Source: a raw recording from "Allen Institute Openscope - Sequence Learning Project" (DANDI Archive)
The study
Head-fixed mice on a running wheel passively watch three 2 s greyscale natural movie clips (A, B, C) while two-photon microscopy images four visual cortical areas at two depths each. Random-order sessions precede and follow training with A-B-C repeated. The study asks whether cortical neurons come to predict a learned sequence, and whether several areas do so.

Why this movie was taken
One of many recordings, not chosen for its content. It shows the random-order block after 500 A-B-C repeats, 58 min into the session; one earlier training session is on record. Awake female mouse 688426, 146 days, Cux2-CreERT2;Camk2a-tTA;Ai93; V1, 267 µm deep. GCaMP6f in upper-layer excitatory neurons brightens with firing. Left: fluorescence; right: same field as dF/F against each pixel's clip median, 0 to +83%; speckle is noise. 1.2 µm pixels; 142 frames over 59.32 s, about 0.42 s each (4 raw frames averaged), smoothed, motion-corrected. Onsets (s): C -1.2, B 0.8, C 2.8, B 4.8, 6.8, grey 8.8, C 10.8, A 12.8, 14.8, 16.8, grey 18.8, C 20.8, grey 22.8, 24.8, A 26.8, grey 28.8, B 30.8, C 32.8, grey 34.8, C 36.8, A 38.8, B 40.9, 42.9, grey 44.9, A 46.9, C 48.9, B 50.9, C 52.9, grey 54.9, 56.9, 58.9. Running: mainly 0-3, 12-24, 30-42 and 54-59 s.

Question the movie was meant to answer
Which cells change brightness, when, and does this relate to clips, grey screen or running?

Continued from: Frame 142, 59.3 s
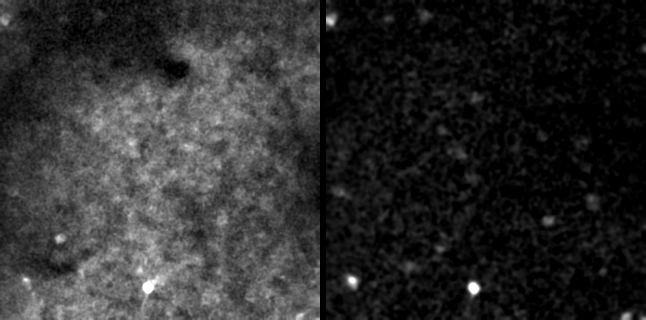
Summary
Layer 2/3 pyramidal cells in V1 combine visual drive, recurrent input and behavioural state, and GCaMP6f reports their recent spiking. Over 59 s, small and changing sets of cells fired in bursts, mostly lasting one to a few frames, against neuropil that varied by a few per cent.

A left-of-centre soma fired 1.2 to 1.5 s into five of the eight Cs (0.0, 4.2, 22.3, 38.3 and 50.1 s), running or still, and in no other clip. A row of right-hand somata fired in the four As seen while running (14.3, 16.4, 17.7 and 40.0 s) and in neither stationary A. An upper-right cell surged late in three back-to-back As (14.3, 16.4, 18.5 s), with a lower-left cell firing alongside. Neither responded in later As, and the upper-right cell fired again under grey at running onset (29.9 s) and at a B-to-C switch (32.8 s).

Other bursts came under grey: around running onset (30.3 s), at rest (46.3 s) and while running (56.8 and 59.3 s). The field also fell nearly silent both while running (36.2, 40.8 s) and at rest (49.2 s). Recurrent input and shifting excitability probably shaped which cells fired.

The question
The movie answers this partly. The best link to a clip is the left-of-centre C cell. In the same field five days earlier, before training, a soma at its site also fired 1.3 s into a C, so the response was probably not learned. Movie responses in other V1 recordings are likewise episodes fixed in time but variable in strength [PMC8397750]. The right-hand row fits a response to A that needs running, as locomotion raises layer 2/3 excitatory responses [PMC5030095]; its timing within A is loose, and six As are few. The upper-right cell's A-locking does not hold up. The lower-right cell fired in B and twice early in C, so it is not B-selective.

Grey did not silence the network. Running coincided with recruitment at 30.3 s but was neither necessary nor sufficient for strong firing. The tissue's fine texture stayed constant across running and rest, so movement in depth is an unlikely cause of these changes. Learned prediction cannot be judged from one short clip with few matched transitions.

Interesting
1. One soma marked a moment late in C across running, rest and different preceding clips, with its amplitude varying from none to over 60%. Variable gain on a fixed visual response fits; chance selection among some 200 active sites is the main alternative, weakened by the earlier session. Confidence is moderate. Test: align this cell to every C in both sessions, modelling running and pupil.

2. The upper-right cell kept time with three As, then fired under grey and at a B-to-C switch, always during running. A running-gated cell with a temporary rhythm near 2 s, or a context effect of repeated A, could explain this. Confidence is high that it is not A-selective, low on the cause. Test: align it to running onsets and to isolated and repeated As.

3. Scattered cells fired together under grey at 46.3 s and 59.3 s. These could be spontaneous network events or brief arousal changes. Confidence is moderate that the firing was real, given lit processes, but low that the two events are alike. Test: detect all such events, compare them with shuffled data and pupil size, and check other areas and depths.

